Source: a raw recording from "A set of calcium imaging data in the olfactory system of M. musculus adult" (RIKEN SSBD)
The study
In vivo two-photon GCaMP imaging of the adult mouse olfactory system (sensory neuron cell bodies, their axon terminals in glomeruli, mitral/tufted cells), comparing activity during nasal airflow (natural breathing, artificial sniffing or continuous flow) and during odors at several dilutions.

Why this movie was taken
It is one of a series with valeraldehyde/amyl acetate mixtures under periodic or continuous airflow, not chosen for what it shows. Here: mixture 'VALaa' 1:100000 (inferred from the file label; proportions unknown), periodic airflow, one artificial sniff per 0.6 s (inferred). Olfactory bulb of a living mouse, mitral/tufted cells, probably dendrites in glomeruli (inferred); GCaMP variant not recorded. Both panels show the same 509 x 24 µm strip, 0.66 µm per pixel, enlarged 3x. Top: gray fluorescence, fixed contrast, lightly smoothed. Bottom: dF/F against the 41-46 s mean, 4 µm blur; black no change, red +30%, yellow +80%, white +150% or more, blue -25%, cyan -50%. 188 frames, 0.106 s apart, each the mean of 3 scans, 41.0-60.8 s of a 315 s recording. Stimulus times are not recorded; first of six presentations at about 48 s, inferred from other sampled trials. No motion or bleaching correction; detector offset not subtracted.

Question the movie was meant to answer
Does fluorescence along the strip change with the odor mixture or with the sniff cycle, and if so where and when?

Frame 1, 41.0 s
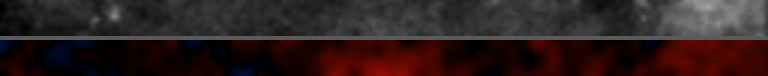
Mitral and tufted cells, the output neurons of the olfactory bulb, are reporting their calcium here through GCaMP, probably in the dendritic tufts they send into glomeruli. Each glomerulus collects axons from sensory neurons that express the same odorant receptor. Those axons release glutamate onto the tufts, and periglomerular and other local interneurons shape the response through excitation and inhibition. Spikes and synaptic input let calcium into the dendrites, so GCaMP follows activity with a lag. In other work, airflow alone can drive this pathway: sensory axons respond to airflow in about half of glomeruli, because many olfactory sensory neurons are mechanosensitive as well as odor-sensitive [PMC13116878]. The experiment asks how a dilute valeraldehyde/amyl acetate mixture adds to, or disrupts, a rhythm imposed by one artificial sniff every 0.6 s.

The first odor probably has not arrived, yet the tissue is not uniformly quiet. GCaMP sits about 10% above its own pre-odor mean in a glomerulus-sized zone mid-strip, reaching nearly 20% at its core, and about 10% above it in the brightly fluorescent patch at one end. These are probably two glomerular territories; the dimmer opposite end stays near its mean. Since the reference is an average over 41-46 s, these zones must dip below it at other moments. A sniff-evoked calcium peak would fit, but spontaneous activity or slight tissue movement could too, and one frame cannot separate them.

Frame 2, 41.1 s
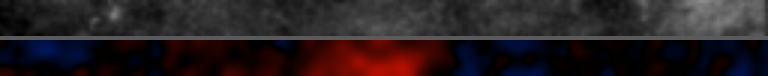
The mid-strip tufts are still gaining calcium. GCaMP there rises from about 10% to 15% above its pre-odor mean, with a core near 23%, and the zone stands out more sharply because the tissue on either side is back at the mean. A signal that persists in one compact, glomerulus-sized zone fits mitral and tufted dendrites sharing one glomerulus and driven by common sensory input, probably airflow or spontaneous firing, since odor is not expected yet.

The bright end territory behaves differently, slipping from about 9% above its mean to just below it within 0.1 s. A drop of about 10 percentage points is small enough for a fast GCaMP variant to follow if sensory drive has just ended, though slight movement or noise cannot be excluded from one step. The two territories are therefore not following the same drive at this moment. Whether either follows the sniff needs several 0.6 s cycles.

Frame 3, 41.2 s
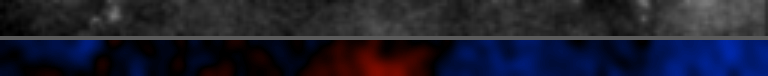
Calcium is now falling, or appears to be, in both territories at once. In the mid-strip tufts GCaMP drops from about 15% above its mean to 7%, and the active zone narrows to a core near 16%. The bright end territory goes from near its mean to about 12% below it, and the tissue between them to about 7% below. The dim end scarcely changes.

The end territory has now lost about 10 percentage points in each of two successive steps, which makes frame-to-frame noise an unlikely cause. The decline would fit mitral and tufted cells coming off sniff-driven input, with calcium being cleared and perhaps interneuron inhibition helping. A slight shift in depth could also dim both, though the steady dim end does not support a uniform change. The mid-strip glomerulus starts its fall later and from a higher level, so its drive may be a different one. If the sniff drives the end territory, it should rise again within about 0.6 s.

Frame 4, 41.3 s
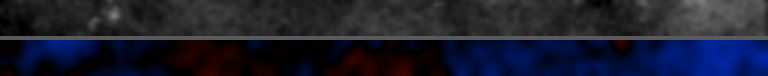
The mid-strip tufts have now lost nearly all their extra calcium. GCaMP there falls from about 7% above its pre-odor mean to 2%, and the compact core breaks into faint patches. The drive to this glomerulus has probably ended, with calcium being pumped out or buffered. Going from 15% to 2% within about 0.2 s points to a fast GCaMP variant, or to a small movement adding to the drop.

The bright end territory stays about 13% below its mean and the tissue beside it about 6% below, their decline having stopped as if at a trough. A sniff-driven decline remains plausible there, but the two regions are no longer falling together, which argues against a single uniform dimming from a depth shift. A weak rise beside the mid-strip zone is no larger than the flicker between frames. Only a recovery within the next few tenths of a second would support a sniff rhythm.

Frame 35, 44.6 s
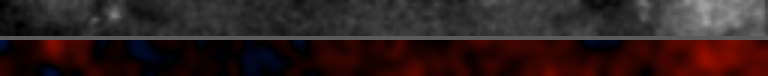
Mitral and tufted cells in the bright end territory are cycling steadily at the sniff period. Since 41.3 s GCaMP there has gone through six pulses, about 0.6 s apart, swinging between roughly 13% below and 9-14% above its pre-odor mean; the latest climbs from 14% below to 13% above in 0.2 s. Adjoining tissue rises and falls in step at about half the size. Airflow-activated sensory neurons releasing glutamate onto these tufts at every sniff would explain it.

The rest of the strip does not share the rhythm. The mid-strip tufts had another brief rise to about 10% near 42.9 s, out of step with the pulses, so their activity is probably spontaneous or driven by something other than the sniff. A compact patch near the dim end reaches about 10% at 44.5 s and is already fading, also as an isolated event, and the tissue between mid-strip and the dim end stays within a few percent of its mean. Fine landmarks stay in place through the cycles. Selective input to some glomeruli therefore fits better than movement dimming and brightening everything.

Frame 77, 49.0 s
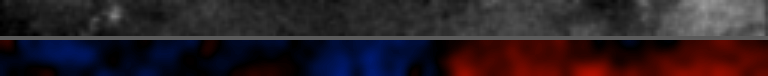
The end territory and its neighbour have kept up their sniff-paced rhythm, and the next pulse is now starting. Seven more pulses have passed since 44.6 s, about 0.6 s apart, with peaks of 7-16% and troughs of 10-16% below the pre-odor mean. The latest trough, at 48.9 s, falls within a frame of where the earlier ones predict, so sniff locking is holding. From there GCaMP in the end territory jumps from 10% below its mean to 11% above in one 0.1 s step, and adjoining tissue from 3% below to 10% above, as tufts receiving the same sensory drive would.

Mid-strip tissue, about 5% low, takes no part, which leaves a sharp border between tissue that is driven by the sniff and tissue that is not. It had a brief rise of its own to about 9% near 47.4 s, and the dim end one of about 15% near 48.2 s; neither recurred with the sniff, so both look spontaneous. Odor may be arriving: adjoining tissue is already higher than on the first step of any earlier pulse. The difference is only a few percent, so this could still be an ordinary airflow pulse.

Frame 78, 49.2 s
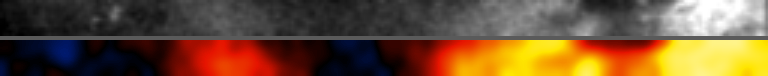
Mitral and tufted tufts in selected glomeruli now surge far beyond any earlier airflow pulse, probably because odor has reached the sensory neurons that feed them. In a single 0.1 s step GCaMP climbs from about 10% to 100% above its pre-odor mean in the bright end territory, and from 10% to about 65% in adjoining tissue. The strip between them reaches less than 40%, suggesting two neighbouring glomeruli. The surge grows directly out of the upstroke that began at 49.0 s, so odor is probably drawn in by the same sniff that would have produced an airflow pulse. A third zone, between mid-strip and the dim end, goes from its mean to about 28% above it. It had shown no clear airflow pulse, and it starts later: the odor may reach its sensory neurons more slowly, or they may need more of it.

Mid-strip tufts only return to about their mean and the dim end barely changes, so this is a selective response. That pattern and steady fine landmarks make movement an unlikely main cause. Whether later sniffs pace the response remains open.

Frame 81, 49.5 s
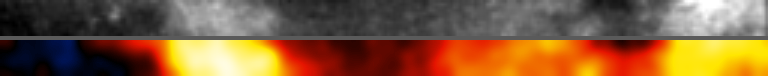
The late-starting glomerulus becomes the most strongly activated site relative to rest. Its GCaMP climbs from about 28% above its pre-odor mean to 100% in one 0.1 s step and to about 130% at 49.4 s, with a core at 150% or more, then eases to about 117%. The responding tissue spans close to 70 µm with a fairly sharp border, about the size of one mouse glomerulus, whose median effective diameter is 78 µm [PMC12686850]. Its rise runs about 0.1 s behind that of the end territory. A response this strong makes weak receptor binding an unlikely reason for the delay; slower odor access, different mixture components or early interneuron inhibition could cause it.

The earlier responders peak first, at 49.3 s, and are already declining: the bright end territory reaches about 120%, then falls to 80%, while adjoining tissue drops from about 80% to 50%. Their tufts' drive is probably waning between sniffs, perhaps helped by inhibition. Mid-strip tissue rises only to about 13%, and least at its centre, so much of that is probably out-of-focus light or processes spreading from the active glomeruli on either side; the dim end stays silent. Staggered peaks argue against movement.

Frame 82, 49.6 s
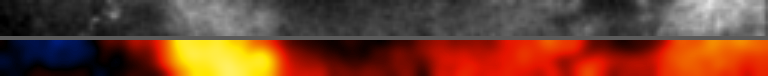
Calcium is now falling in all the responding tufts, so the first surge of the probable odor response is ending together even though its peaks were staggered. In 0.1 s GCaMP in the bright end territory drops from about 80% to 45% above its pre-odor mean, and in adjoining tissue from about 50% to 30%. The late-starting glomerulus loses a smaller share, from about 117% to 86%, and keeps its sharp borders. Its tufts may still be receiving some input, or may simply be at an earlier point in their decay.

A pause in sensory glutamate release between sniffs would explain the shared decline, with calcium extrusion and perhaps periglomerular inhibition speeding it. Losing nearly half the signal in one step implies a decay time of about 0.2 s, which a fast GCaMP variant could follow. Fine landmarks stay in place and the dim end, a few percent below its mean, does not change, so a depth shift is not needed to explain it. These tufts are still well above rest, so any new sniff response would start from that level.

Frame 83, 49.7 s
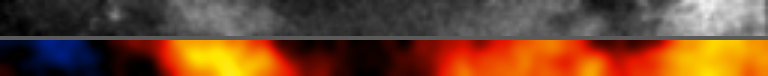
Mitral and tufted cells in the bright end territory are being driven again before their first odor surge has cleared. GCaMP there turns from about 45% back up to 65% above its pre-odor mean, and adjoining tissue rises from about 30% to 40%, with small patches higher. This upturn comes about 0.6 s after the rebound at 49.0 s, as expected if the next sniff brings fresh odor and sensory axons release another pulse of glutamate. One repeat supports sniff pacing, but odor delivered in pulses of similar spacing could look the same.

The late-starting glomerulus keeps falling, from about 86% to 66%, and its active zone shrinks slightly at both edges, while mid-strip tissue returns to near its mean. Opposite changes at the same moment argue against a uniform depth shift. They fit a lag of about 0.1 s between glomeruli, as at odor onset. If that lag is kept, any second response here should appear one step behind the end territory's.

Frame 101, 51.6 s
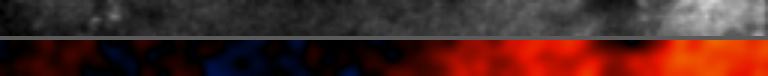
The odor response has run down as a train of sniff-spaced pulses in the end territory and its neighbour, while the late-starting glomerulus dropped out early. The second pulse in the end territory reached about 123% above its pre-odor mean at 49.8 s, matching the first; the following peaks shrink to 86% at 50.4 s and 60% at 51.1 s, and the current one jumps from 10% to 40% in one 0.1 s step. Adjoining tissue follows in step at about 80%, 50%, 35% and now 24%. Odor delivery has probably ended, leaving each sniff to draw in less residual odor, though adaptation of the sensory axons or growing inhibition could also shrink the peaks. In other work, small transients just after odor offset were put down to incomplete clearance from the nose [PMC6597857].

The late-starting glomerulus answered the second pulse only weakly: its decline paused at about 60% from 49.8 to 50.0 s, then carried on to baseline by 50.6 s, and it has stayed there through three sniffs that still drove the end territory. It probably needs more odor, adapts faster or is more strongly inhibited. The dim end shows only weak, irregular rises of 5-10%.

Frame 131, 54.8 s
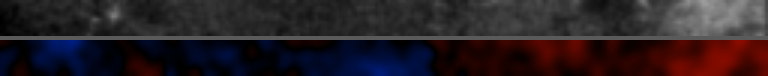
The odor response has faded, and the bright end territory has returned to about its pre-odor rhythm. Its sniff-spaced peaks shrank from about 40% above the pre-odor mean at 52.2 s through 30% at 52.9 and 53.5 s to 19% at 54.1 s, while its troughs were already at the mean by 52.0 s and below it afterwards. The latest pulse climbs from 11% below the mean at 54.5 s to 16% above it, much like the swings before odor, with two-thirds of the rise in the first step. Adjoining tissue follows more weakly, from about 6% below to 6% above. Residual odor probably enlarged each sniff's response until it cleared, leaving airflow-activated sensory axons to drive the tufts.

The upturn comes about 3 s, or five sniffs, after the 51.6 s jump, again favouring sniff pacing. The late-starting glomerulus and mid-strip tissue stay 2-6% below their means throughout, a slow offset rather than a trough shared with the end territory. The late starter thus responded strongly to the probable odor but gives no clear reply to this sniff. The dim end rose briefly by about 8-9% at 54.0-54.4 s, out of step with the pulses. This selectivity favours local input over a depth shift.

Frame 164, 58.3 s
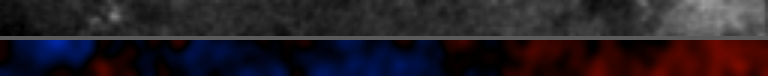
The bulb has stayed in its post-odor state, with no new odor response and the same selective rhythm. The bright end territory has pulsed at every sniff interval since 54.8 s, with peaks of about 12-17% above its pre-odor mean and troughs of 11-14% below. Over 58.0-58.3 s GCaMP there climbs from about 14% below its mean, through it, to 11% above. Adjoining tissue follows from 7% below to 3% above. This trough comes 3.6 s, or six sniffs, after the one at 54.5 s, and no pulse between them is missing, as expected if airflow paces the sensory axons feeding these tufts. Breathing or another body rhythm at the same period could not be told apart here by timing alone.

Small bright structures beside the end territory keep their positions and their contrast with the surrounding tissue through the cycles, so a changing focal plane is not a likely main cause. The late-starting glomerulus remains about 4% below its mean without clearly joining the upswing, so its strong response was probably to odor rather than airflow. Mid-strip tissue is also slightly low and does not follow.

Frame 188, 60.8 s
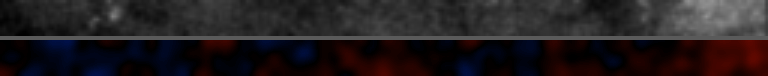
Mitral and tufted tufts in the bright end territory go through another airflow-like pulse, with no new odor response. GCaMP there starts about 13% below its pre-odor mean, crosses it in one 0.1 s step, peaks about 14% above it at 60.7 s and is already falling. Adjoining tissue follows the same course, from 8% below to 7% above, and drops back to its mean. Four sniff-spaced pulses have followed the 58.3 s one, and this trough comes about 2.3 s after the one at 58.0 s, within a frame of four sniffs, which again favours sniff pacing. The pulses are now the size they were before odor, so the odor left no lasting change in this airflow response.

Mid-strip tissue drifts up from about 7% below its mean to 3% above as the bright territory fades. Over the preceding sniffs it has wandered slowly between 10% low and a few percent high without following each pulse, so this looks like its own irregular activity rather than a delayed sniff response. The late-starting glomerulus hovers within a few percent of its mean, with no clear sniff reply, so its strong response still looks odor-driven.

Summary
Olfactory sensory axons release glutamate onto mitral and tufted dendrites in glomeruli, and GCaMP reports the resulting calcium. Before odor, the bright end territory swings about 13% either side of its mean, and its neighbour about half as much, in an unbroken rhythm of 0.60 s. Mid-strip and dim-end tissue show only irregular, brief rises of their own.

At about 49.1 s, probably on odor arrival, the end territory and its neighbour surge on the upstroke of a pulse. A distant glomerulus follows about 0.1 s later and reaches about 130% at 49.4 s, its core 150% or more. The end territory's second pulse, at 49.8 s, equals its first at about 120%. The late starter only pauses in its decline then and is at baseline by 50.6 s. The end territory keeps pulsing with shrinking peaks until about 54 s, then resumes its earlier rhythm at its earlier size.

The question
The movie answers it largely. Fluorescence clearly rises with the probable odor, and only in certain places: 49.2-49.5 s shows strong responses in the end territory, its neighbour and the late-starting glomerulus, while mid-strip tissue changes little and the dim end not at all. Cycling at the sniff period is also clear in the end territory and its neighbour, before (41.0-44.6 s), during (49.0-51.6 s) and after odor (54.8, 58.3, 60.8 s). Its cause is better supported by companion recordings of the same strip. Under continuous airflow the 0.6 s rhythm is lost, and under periodic airflow with the other mixture it is present. Periodic nasal airflow therefore drives it, rather than heartbeat or ongoing breathing; stable landmarks and silent neighbours argue against airflow-linked movement. Sensory mechanosensitivity is the likely route but was not measured. Continuous-flow recordings also show two odor peaks about 0.6 s apart, so the first two pulses here may partly reflect odor delivery; only the later train is clearly sniff-paced. Peak responses to the two mixtures are similar, but one presentation of each and no single-odor trials leave mixture effects unjudged.

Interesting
1. The end territory's troughs return to the mean by about 52 s, while its peaks stay about 30-40% high until 53.5 s. Under continuous airflow its response instead fades smoothly. Residual odor may boost each sniff's input without sustaining firing between sniffs. I am sure of the pattern, less of the cause. Measuring odor at the nostril and imaging sensory axon terminals would test this.

2. The late starter responds strongly, about 0.1 s late, and ends early. It also lags the end territory under continuous airflow, so the delay does not depend on sniff pulses. Any airflow rhythm in it is only about 1%, near the limit of detection. Its receptor neurons may be weakly mechanosensitive, or inhibition may mask their drive; in other work only about half of glomeruli respond to airflow [PMC13116878]. I am fairly sure of the difference. Varying airflow without odor, imaging its sensory terminals and blocking GABA receptors locally would separate these explanations.

3. Mid-strip tufts rose by about 15% at 41.1 s and by about 10% near 42.9 and 47.4 s, each for a few tenths of a second, and a patch at the dim end did so at other times, up to 15% at 48.2 s. None keeps step with the sniff. Compact, independent events suggest spontaneous or centrally driven activity, though I am unsure of the source. Longer odor-free recordings with a calcium-insensitive reference fluorophore would help.

